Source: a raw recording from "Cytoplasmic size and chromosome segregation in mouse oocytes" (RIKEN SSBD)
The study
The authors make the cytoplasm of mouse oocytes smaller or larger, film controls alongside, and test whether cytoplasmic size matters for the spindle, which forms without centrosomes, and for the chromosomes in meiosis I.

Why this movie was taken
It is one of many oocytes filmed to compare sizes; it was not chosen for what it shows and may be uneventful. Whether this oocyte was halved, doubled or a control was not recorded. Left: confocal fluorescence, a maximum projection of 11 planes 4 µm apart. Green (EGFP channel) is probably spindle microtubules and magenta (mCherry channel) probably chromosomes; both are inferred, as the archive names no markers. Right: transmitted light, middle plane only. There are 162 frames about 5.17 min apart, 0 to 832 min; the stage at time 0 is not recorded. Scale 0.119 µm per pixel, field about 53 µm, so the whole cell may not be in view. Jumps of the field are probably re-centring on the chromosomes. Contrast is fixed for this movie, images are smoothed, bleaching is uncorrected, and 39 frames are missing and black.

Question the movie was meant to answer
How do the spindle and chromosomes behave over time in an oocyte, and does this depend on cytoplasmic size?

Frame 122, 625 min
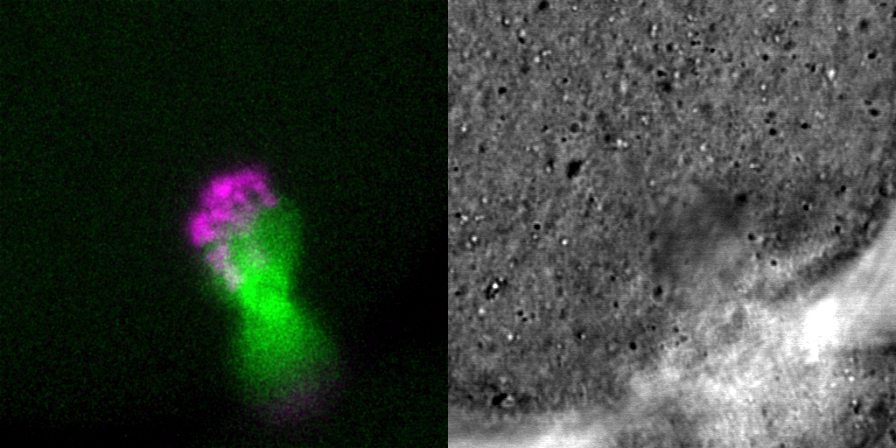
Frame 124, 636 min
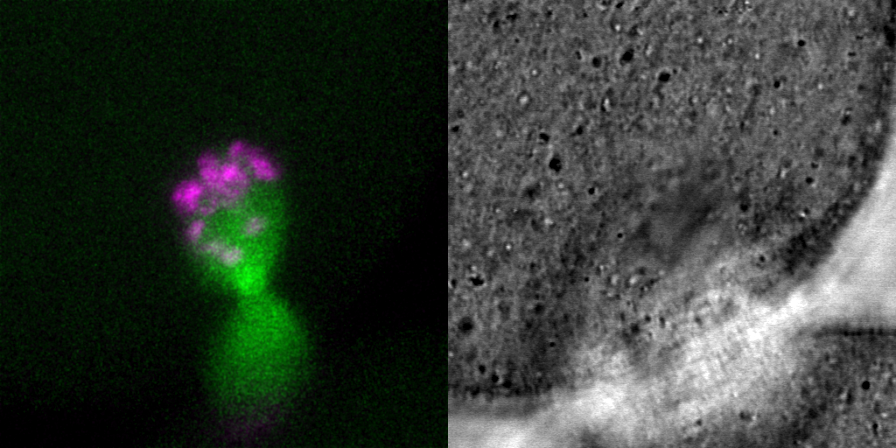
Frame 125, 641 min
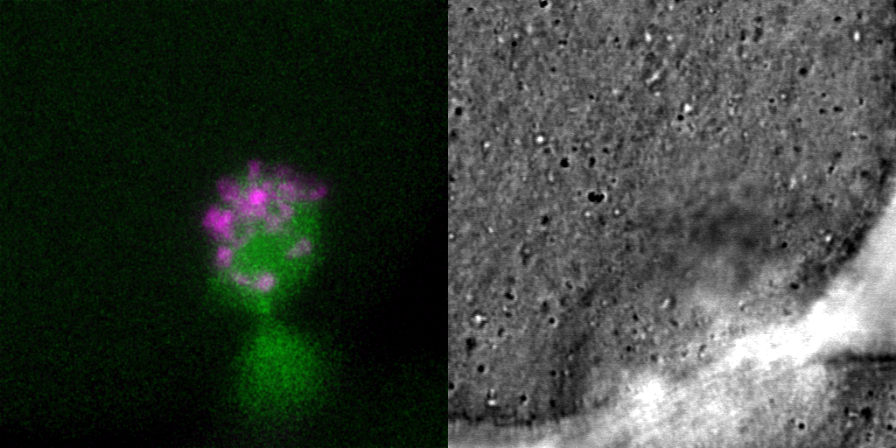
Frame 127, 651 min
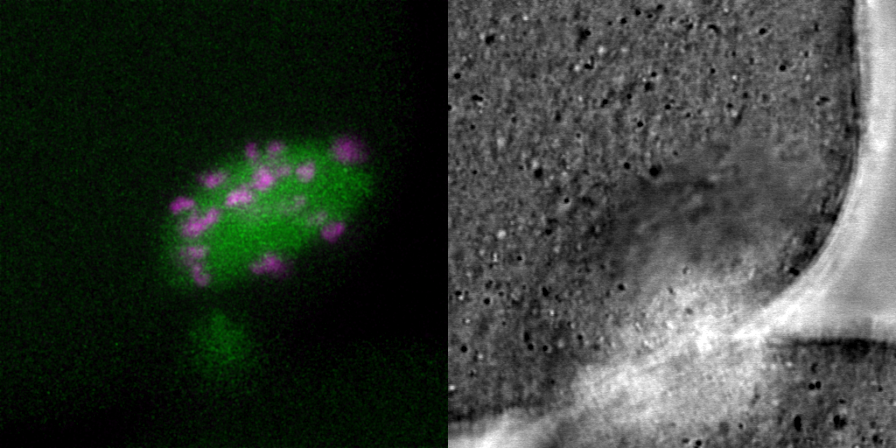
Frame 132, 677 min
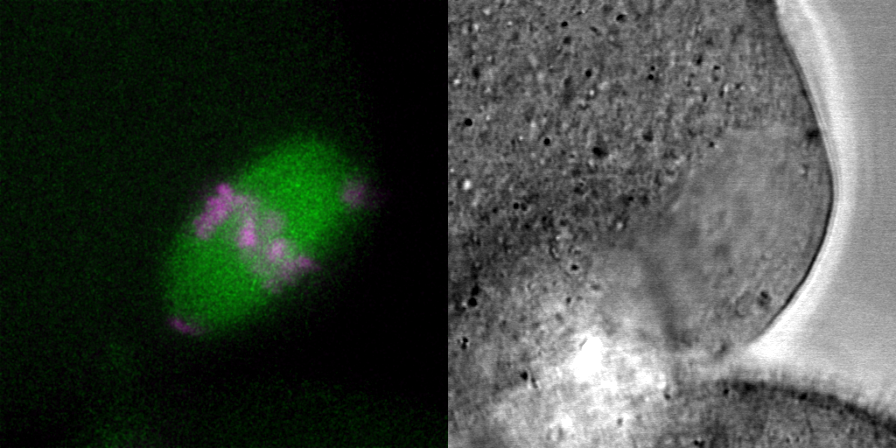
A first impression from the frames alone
Residual anaphase microtubules become a meiosis II spindle across the old axis within about 10 min. Seen: a rounded mass at 641 min, linked to the neck by a thread, is an elongated array at 651 min with its long axis turned by roughly 65°, and chromosomes lie along its whole length. Known: oocytes go to meiosis II without interphase. Inference: old polymer may be reused as a template and repolarised, rather than dissolved and nucleated afresh. Rolling of an already elongated mass could mimic some of this.

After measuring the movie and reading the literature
Second egg spindle forms fast across old axis
In three of three dividing mouse eggs, microtubule signal left inside the egg after the first division fell and roughly doubled again around the chromosomes, and in two of the three it was seen to stretch into a new spindle steeply across the old one.

First, what was not tested: whether old microtubules are physically reused. That needs marked tubulin or volumes; these are maximum projections.

When a mouse oocyte finishes its first meiotic division it builds a second spindle without an interphase nucleus (established knowledge). The first reader saw the egg-side microtubules change within 10 min from a rounded mass into an elongated array across the old axis, and inferred reuse.

The observation holds. The mass is 19.2x14.3 µm at 641 min, 27.9x15.0 at 651 and 33.9x15.0 at 662 min, its axis moving from 78° through 44° to 27°; the old figure lay at 94-108°. Chromosomes pass from cap to shell, then line the array and congress. Threshold, repeated frames and gain do not explain it.

It is not in-plane rotation: the same cell's metaphase I spindle turned about 54° with length and width nearly unchanged. Projection remains a caveat. A rod tilting up from depth would need 33 µm of depth at 641 min, which the 40 µm stack allows. Against this, the half-spindle lay in plane just before, and the L5 polar-body array narrowed as it doubled in length.

Loss and regrowth occur in 3 of 3 dividing oocytes: 182, 80, 166 in the main movie; 118, 57, 126 in L5; 60, 38, 80 in L19. Lengthening across the old axis was seen in 2 of 3 oocytes; L19's did not clearly lengthen in view. The 10-min timing holds for 1 of 3: L5 took 30-35 min from its minimum, mostly as a near-round array, and its axis drifted. L20 never divides.

The best reading is large but incomplete loss, then chromosome-centred regrowth. Green concentrates at chromosomes in all three, though partly because chromosomes move into the mass. Facts favouring reuse are that 44-63% of signal always remains and that the L5 polar body loses only about 30% before lengthening. L19's cytoplasm level drifts, weakening its numbers. Marker rebinding cannot be separated from new polymer.

The source paper was not found; its abstract treats meiosis I. PMC7253481 already reports a bipolar meiosis II spindle within 0.1 ± 0.1 h of entry into meiosis II, and PMC6680117 the scatter and congression of chromosomes. A steep axis is expected, since the metaphase II spindle lies parallel to the cortex and data support a perpendicular meiosis I spindle. What remains is a rough measure of surviving signal and angle in three cells, so I score the finding as real, ordinary and largely known.

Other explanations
1. Old polymer reused as template and repolarised (first reader): about 15% as main mechanism. For: 44-63% remains at the minimum in 3 of 3 oocytes, and the L5 polar body keeps about 70%. Against: signal falls by 37% to over 56% and regrows; L5's oocyte array is near-round meanwhile. Untested: needs marked tubulin.
2. In-plane rotation of an already elongated mass: under 3%; contradicted by the rotation control.
3. Tilting of a rod from depth into the plane: about 8% alone, and may contribute. In the main movie a fixed 33.9 µm rod would need 77° tilt and 33 µm depth at 641 min, which fits the 40 µm stack, and width is constant as tilt predicts. Geometry therefore does not exclude it. Against: the half-spindle lay in plane at frames 122-124, where the same rod would already need 81° tilt. The L5 polar-body array narrows 14.9 -> 11.6 µm while lengthening 18.3 -> 37.2 µm, unlike simple tilting.
4. Gain, bleaching, repeated frames or threshold: under 2%. Changes in depth or focus could still alter sums.
5. Marker unbinding and rebinding without polymer change: about 10% contribution; untestable here.

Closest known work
Nearest, PMC7253481 (opened): live 3D mouse oocytes with EGFP-Map4 and H2B-mCherry; 'relatively rapid reformation of a bipolar-shaped MII spindle within 0.1 ± 0.1 h after entry into MII', against 3.4 ± 1.3 h in meiosis I. Same: bipolar reformation in minutes. Left as new: the loss-and-regrowth measure and the old-to-new angle, absent from the passages read; small numbers, from projections.
PMC6680117 (opened at passages): anaphase I to interkinesis 40 ± 7 min, interkinesis 40 ± 7 min, prometaphase II 70 ± 20 min with chromosomes up to 15 µm from the centre. Same: chromosomes scatter and congress. Differs: microtubules not followed in the passages read.
PMC2556383 (opened at passages): TPX2 highest in meiosis II; altering RanGTP impairs meiosis II but not meiosis I spindle assembly. Fits a chromosome-driven route; no fate of anaphase polymer.
PMC8448345 (not opened; abstract): metaphase II spindle held parallel to the cortex.
PMC6168559 (opened at passages): reports data for a meiosis I spindle perpendicular to the cortex around anaphase, and notes contrasting opinions. Together these make a steep new axis expected.
PMC4319955 and PMC12457643, opened at passages: no reuse of anaphase I microtubules there.

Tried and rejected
- Unsplit segmentation merged oocyte and polar-body halves (31 µm at frame 125); its sizes were discarded, only its old-axis angle kept.
- In-plane rotation: rejected by control.
- Tilt model: not rejected by geometry in the main movie.
- Gain, focus, repeated frames, bleed-through: no explanation found, but L19's cytoplasm level is unsteady.
- The main movie's polar-body half falls 57 -> 3 over frames 124-129, but it may leave the stack, so loss there is not claimed.
- L19 oocyte axis: mass cut by the field edge in frame 100 and apparently at 102-105; later angles scatter in a near-round mass; no angle claimed.
- Transmitted light too defocused to show depth.
- Searches for reuse of anaphase I microtubules found none.

